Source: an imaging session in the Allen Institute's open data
# Lopsided inhibitory cells: somatostatin neurons in one patch of visual cortex share their likes and dislikes

Inhibitory neurons are often pictured as an even blanket over the cortex, pooling whatever their neighbours do and damping it in proportion. The somatostatin (SST) cells in this patch of mouse primary visual cortex were far from even. Shown slow, strong gratings, 49 of 54 visually driven cells preferred one of three adjacent directions of motion out of eight. Vertical bars recruited only about a fifth as much activity as those favoured directions. When the bars moved fast, the range narrowed again, mostly to horizontal bars. And although the mouse hardly ran, responses were 2.7 times larger when it fidgeted.

If calcium in these cells reflects their output, the inhibition they supplied differed several-fold between patterns of identical contrast, and between moments a few seconds apart.

## The cells and the experiment

Other work has established the outline of the circuit. SST cells are driven mainly by nearby excitatory pyramidal neurons and inhibit those neurons' dendrites in return. They also inhibit, and are inhibited by, a second class of interneuron, the VIP cells. SST cells respond best to large, high-contrast patterns and are thought to restrain the cortex when it is strongly driven.

Here a 12-week-old male mouse expressed the calcium indicator GCaMP6f in SST cells. A two-photon microscope followed a 400 µm square of cortex at eight depths, from 60 to 392 µm, about 9.5 times a second for an hour. The mouse stood head-fixed on a disc that it could turn. It had no task, so the session shows passive vision and says nothing about learning.

The mouse saw 1,120 trials, nearly all of them a striped grating drifting for two seconds in one of eight directions, followed by a second of grey. Four 14-minute blocks alternated. In contrast blocks, gratings drifted at one cycle per second (1 Hz) and ranged from 5 to 80% contrast. In speed blocks, contrast stayed at 80% and drift ranged from 1 to 15 Hz, or 25 to 375 degrees per second. Six minutes of grey divided the session in half.

Of 117 cell bodies, 55 were reliably excited in a way that depended on the grating, and none was reliably suppressed by strong gratings overall. The rest were mostly dim. Among the 39 brightest, 29 responded, so the true responsive fraction probably exceeds a half. One responder may not be an SST cell and is described separately, leaving 54. The typical one brightened by about 130% to its best slow grating. "Population response" below means the average across these cells, each scaled to its own best response. Ranges in brackets are 95% confidence intervals.

## Selective cells that agree with one another

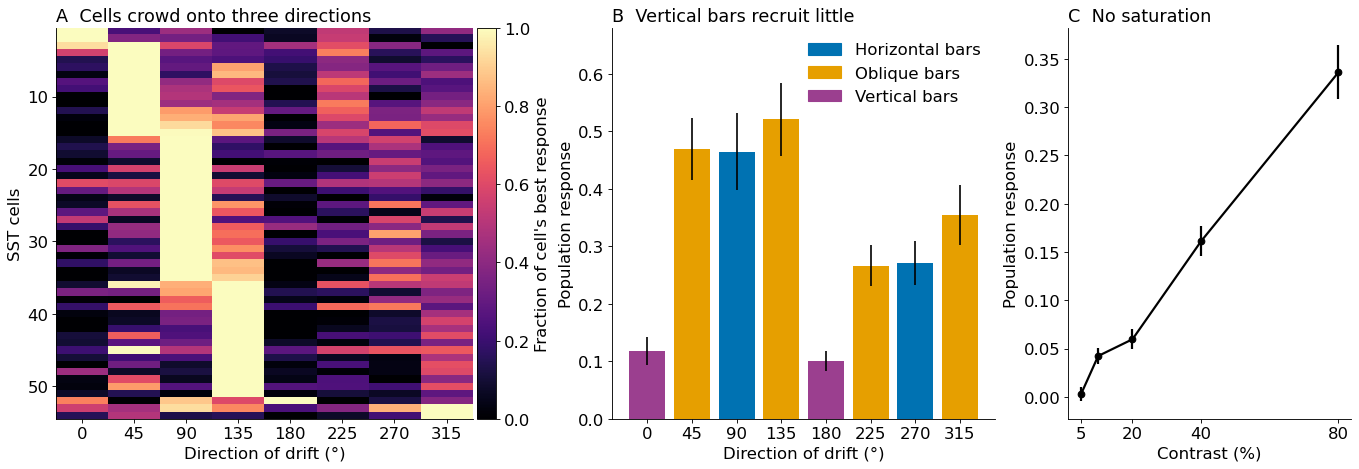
Individual SST cells were selective. With slow, strong gratings, the median cell gave about a third of its preferred response when the bars were turned through a right angle, and 57% when the motion was reversed, judged on trials not used to find its preference. Together the cells identified which of four orientations was on the screen in 91% of held-out trials, against 25% by chance.

The surprise is how much they agreed (panel A). Twenty cells preferred horizontal bars drifting in one direction, labelled 90°. Another 13 and 16 preferred the oblique directions on either side. Because the cells fluctuate together, chance alone would put about 33 in some three adjacent directions, but rarely 49. Only three cells preferred vertical bars, which by the rig's usual convention drift forwards or backwards past the animal. Across the population, vertical bars evoked 22% (16–29%) of the response to the three favoured directions (panel B; error bars are standard errors). The three directions opposite the favoured ones evoked 61%.

The neglect of vertical bars held when the mouse was still (25%) and in both halves of the session (17% and 28%). The preference for one direction over its opposite was less secure. The favoured three claimed 50 cells in the first half but only 31 in the second, and had no clear advantage over their opposites at 40% contrast. The mesh of SST fibres around the cells shared the bias, but its signal was about a fifth as large, and the cells showed the bias whether or not that background was removed.

Selectivity itself has precedent. Ma and colleagues (2010) found SST cells as sharply tuned as excitatory neurons, and a preprint by Ogando and colleagues (2025) reports that they are recruited by, and inhibit, pyramidal cells of similar tuning. On the other hand, Millman and colleagues (2020), sampling layer 4 in several mice, found weak selectivity and varied preferences. A plausible explanation for the agreement here is that neighbouring SST cells draw on the same pool of pyramidal cells. A modest bias in that pool, passed through a threshold, would become a large bias in all of them. The bias could be peculiar to this part of the visual field, and would then average away in a survey of many sites.

## Weak patterns recruit little

Contrast gave the standard result (panel C above). Relative to 80% contrast, the population response was 1% at 5% contrast, 13% at 10%, 18% at 20% and 48% at 40%. It showed no sign of levelling off, and 52 of the 54 cells responded most to the strongest gratings. Responses took 0.37 seconds to reach half their height, a figure that includes the indicator's lag, and largely persisted while the grating stayed on.

This fits the findings of Millman and colleagues, in which SST cells dominate at high contrast and VIP cells at low contrast. Cells driven by accumulating local excitation should join in mainly when the cortex is already busy. In this patch, though, orientation mattered as much as contrast. Slow horizontal bars at 20% contrast recruited about as much SST activity as vertical bars at 80%.

## Speed removes the obliques and largely spares the horizontals

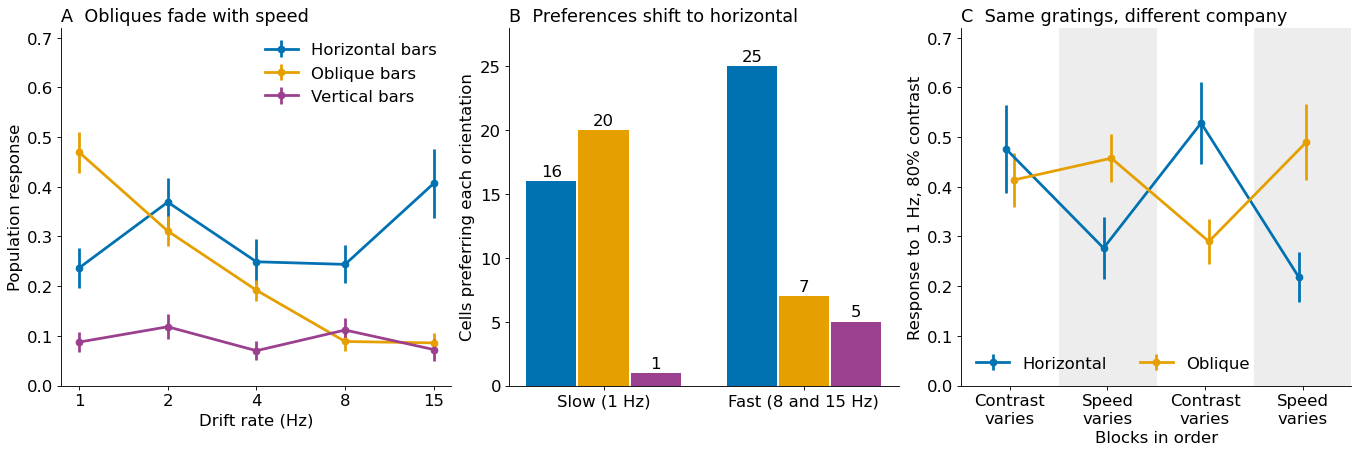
Averaged over directions, the cells preferred slow drift, and their response at 15 Hz was about half that at 1 Hz. That average hides two different behaviours (panel A). Responses to oblique bars fell steadily with speed. At 8 and 15 Hz they were 22% (15–30%) of their size at 1 and 2 Hz. The fall was nearly identical in the two speed blocks, and as steep when the mouse was still.

Responses to horizontal bars showed no overall fall within speed blocks. Their fast-to-slow ratio was 1.08 (0.78–1.51), or 0.85 after allowing for movement. This ratio was unsteady, at 0.6 in one block and 1.8 in the other, so the apparent peak at 15 Hz deserves little weight. Against the stronger slow responses of the contrast blocks it was 0.6. In both speed blocks, however, fast horizontal bars clearly beat fast obliques, by a factor of 3.7 overall.

Single cells changed their preference accordingly (panel B). Among 37 cells that still responded to fast gratings, 20 preferred an oblique at 1 Hz. At high speed only six of those 20 still did, while 11 had switched to horizontal and three to vertical. By comparison, 14 of the 16 horizontal-preferring cells kept their preference. Fast gratings also recruited the population later, with half height reached at 0.54 seconds for 15 Hz.

A preferred orientation was therefore not a fixed property of these cells. Preferences in mouse visual cortex are known to shift with stripe width (Pattadkal and colleagues, 2018), and here they shifted with speed. My guess is that each SST cell sums at least two sets of excitatory inputs: a slow set covering oblique and horizontal bars, and a speed-tolerant set dominated by horizontal bars. A duller possibility remains open, which is that the monitor renders very fast gratings differently depending on their orientation.

## The same grating counts differently in different company

Slow gratings at 80% contrast appeared in all four blocks, so the cells met identical stimuli against two different backgrounds. They did not treat them identically (panel C above). Horizontal bars roughly tied with obliques in the first contrast block, lost in the first speed block, won in the second contrast block and lost again in the last.

After allowing for movement, the balance of horizontal to oblique responses in speed blocks was 0.52 (0.36–0.75) of its value in contrast blocks. Horizontal responses were about 30% lower, and oblique responses 15 to 40% higher, depending on how a slow decline over the hour is allowed for. The shift appeared in both halves of the session and in still trials alone. A steady drift in focus or alertness would not readily produce this zigzag.

Adaptation is the natural candidate. Populations in visual cortex respond less to stimuli that are common (Tring and colleagues, 2023). All orientations were equally common here, but in speed blocks horizontal bars drove these cells at every speed and obliques only when slow, so the horizontal inputs may have been turned down. Indeed, a horizontal grating directly following another evoked about a fifth less than usual, while obliques showed no clear loss. Such repeats explain only part of the shift, since the balance was still about 0.6 without them. A slower rebalancing between inputs would fit, but that is a guess. This effect was not predicted and rests on 168 trials in four blocks, which makes it the finding most in need of repetition.

## Responses nearly triple during a fidget

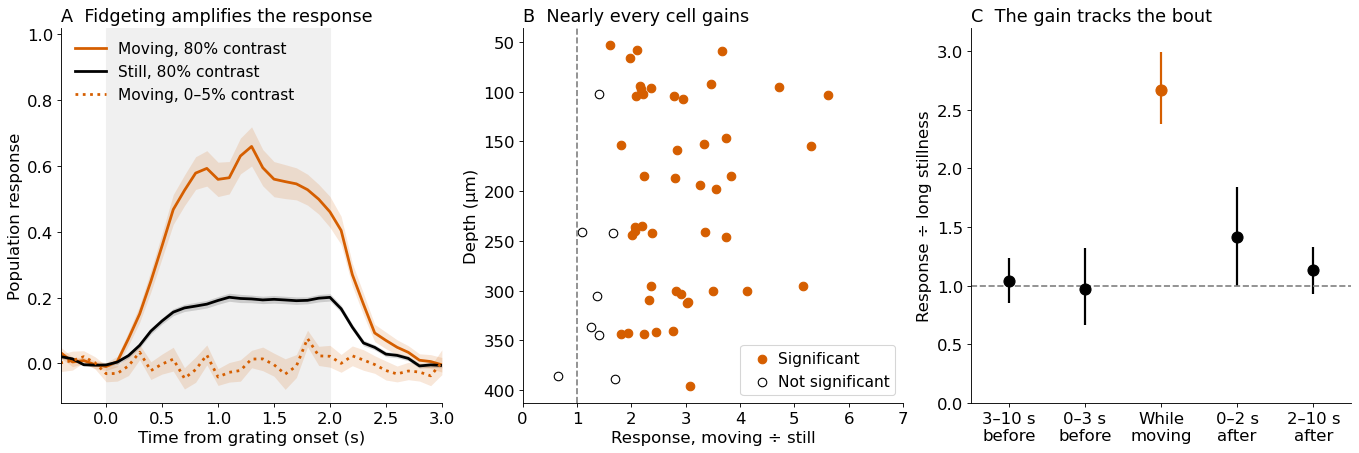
This mouse exceeded 5 cm/s for only 0.5% of the session. It did rock and shuffle the disc about 13% of the time, at an average of 1.6 cm/s, and nearly a third of that travel was backwards.

These small movements went with a large change (panel A). Strong gratings seen during movement evoked 2.7 times (2.4–3.1) the response to the same gratings seen in stillness, comparing 85 trials with 474. Shifting the movement record in time never gave a ratio above 1.4. The gain rose steeply with very little movement. Twitches averaging 0.1 to 0.5 cm/s went with a 1.8-fold response, and speeds above 1 cm/s with a 2.9-fold one.

The cells were close to unanimous (panel B). Forty-six of the 54 were significantly amplified and none was significantly reduced. The median gain was 2.4 and the largest 5.6. Differences between cells were partly stable, with a rank correlation of 0.44 between the two halves of the session, but did not depend reliably on depth.

The gain needed a visual response to act on. Responses to faint gratings of 10 and 20% contrast at least doubled, but on blank and 5% contrast trials the population stayed flat while the mouse moved. During 47 seconds of movement in the long grey period, a handful of cells brightened and a handful dimmed, and the average changed by about 1% of a best visual response. This argues against brain motion as the source of the gain, since motion would disturb the image whatever was on the screen.

The gain gave no advance warning of movement (panel C, with 95% intervals). Gratings that ended within three seconds before a bout evoked 0.97 (0.67–1.3) times the response in long stillness. In the two seconds after a bout the ratio was 1.4, and over the following eight seconds it was 1.1. A rise in the last fraction of a second could have been missed, but there was no sign of a slow build-up.

Running is known to enhance SST responses to visual patterns, especially large ones (Pakan and colleagues, 2016; Dipoppa and colleagues, 2018). That runs against the simplest circuit model, in which movement excites VIP cells and so silences SST cells. In this mouse, real running was unnecessary. A plausible mechanism is a brief burst of arousal, in which acetylcholine and noradrenaline strengthen pyramidal responses and bring SST cells closer to threshold. Pupil size and gaze were not available, so arousal, eye movement and body movement cannot be separated. Dipoppa and colleagues also saw running raise SST activity on a grey screen, which the fidgets here did not do on average.

## Responses in stillness fade over the hour

Responses in the second half of the hour were less than half their earlier size, and much of that was optical. The median cell's resting brightness also halved, the two changes tracked each other across cells (correlation 0.83), and nine cells grew brighter. The focus was probably sliding through the tissue, and the other comparisons here allow for brightness.

A decline remained after that allowance. In the still mouse, responses fell to 0.62 (0.50–0.75) of their earlier size, and even the 13 cells whose brightness held steady lost about half. Responses during movement showed no detectable fall, at 0.98 (0.6–1.6), so the movement gain grew from about 2.0 in the first half to 3.2 in the second. My guess is growing drowsiness or habituation that each bout briefly lifted.

## Cells that broke the rules

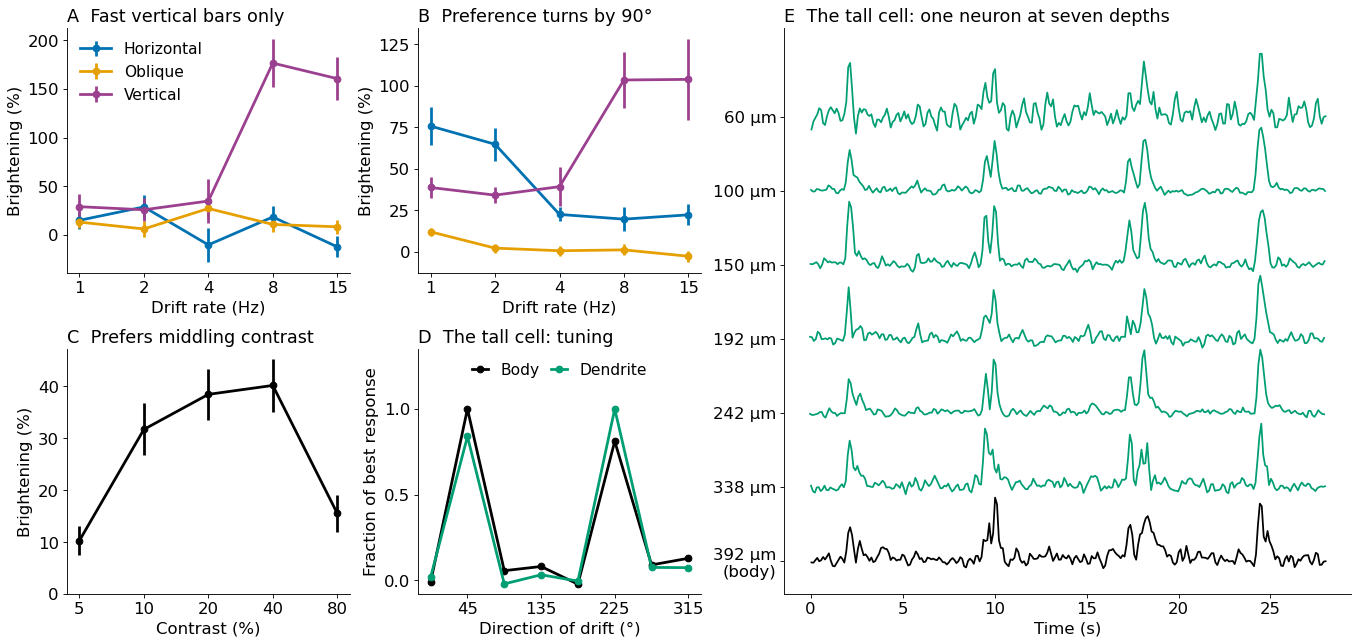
A few cells answered exactly what the majority ignored. One profile, 100 µm deep, brightened by 160 to 180% to vertical bars at 8 and 15 Hz, and by less than 40% to every other combination of orientation and speed (panel A). Its response jumped fivefold between 4 and 8 Hz. A cell 50 µm deeper and about 90 µm to the side preferred horizontal bars two to one when they were slow, and vertical bars five to one when they were fast (panel B). Both patterns repeated in each half of the session. Their different responses to slow bars suggest separate neurons, but their fast responses rose and fell together from trial to trial (correlation 0.8), and the first, cut off by the edge of the image, may be a fibre. A third, weaker example lay beneath them. They may share a local input tuned to fast forward and backward motion. They do show that vertical bars reached this cortex and could drive an SST cell strongly.

Another cell, at 304 µm, broke the contrast rule (panel C). It brightened by about 40% at 20 and 40% contrast but by only 16% at 80%, and showed this drop in both contrast blocks and during stillness. That profile leans towards the one described for VIP cells. It may be inhibited by other interneurons once they are fully recruited.

The oddest signal appeared at seven of the eight depths at once (panel E). A large cell body at 392 µm flashed together with six profiles above it, which lay along a gently leaning path up to a depth of 60 µm. This is almost certainly one neuron with a process climbing more than 330 µm. Of 168 events seen in the middle of that process, 74% were detectable in the body and about half at the top, where the signals were noisier. Body and process had the same narrow tuning to one oblique orientation, with other directions evoking 13% of the peak or less (panel D).

This cell's events lasted about half a second, against about a second in the typical SST cell. Its shape and behaviour suggest a deep pyramidal neuron whose bursts invade its main dendrite. The mouse line is known to label some non-SST interneurons (Hu and colleagues, 2013), but a stray pyramidal cell is my conjecture, and an SST cell with a long ascending process remains possible.

## What this patch suggests

Calcium signals exaggerate differences between weak and strong firing, so the ratios here may be larger than those in spikes. Neither the pyramidal population nor synaptic inhibition was measured, and this is one site in one mouse.

Within those limits, the SST cells here were governed by two largely separate influences. The pattern on the screen decided which cells were recruited, with a strong shared bias that changed with speed. The animal's state scaled nearly all of them together, within seconds. If these cells inhibit the neurons that excite them, a bias in their activity could serve to flatten a bias in the excitatory population. If they inhibit their neighbours indiscriminately, slow vertical edges would pass through this patch with unusually little restraint. Recording both populations at one site would tell these possibilities apart.

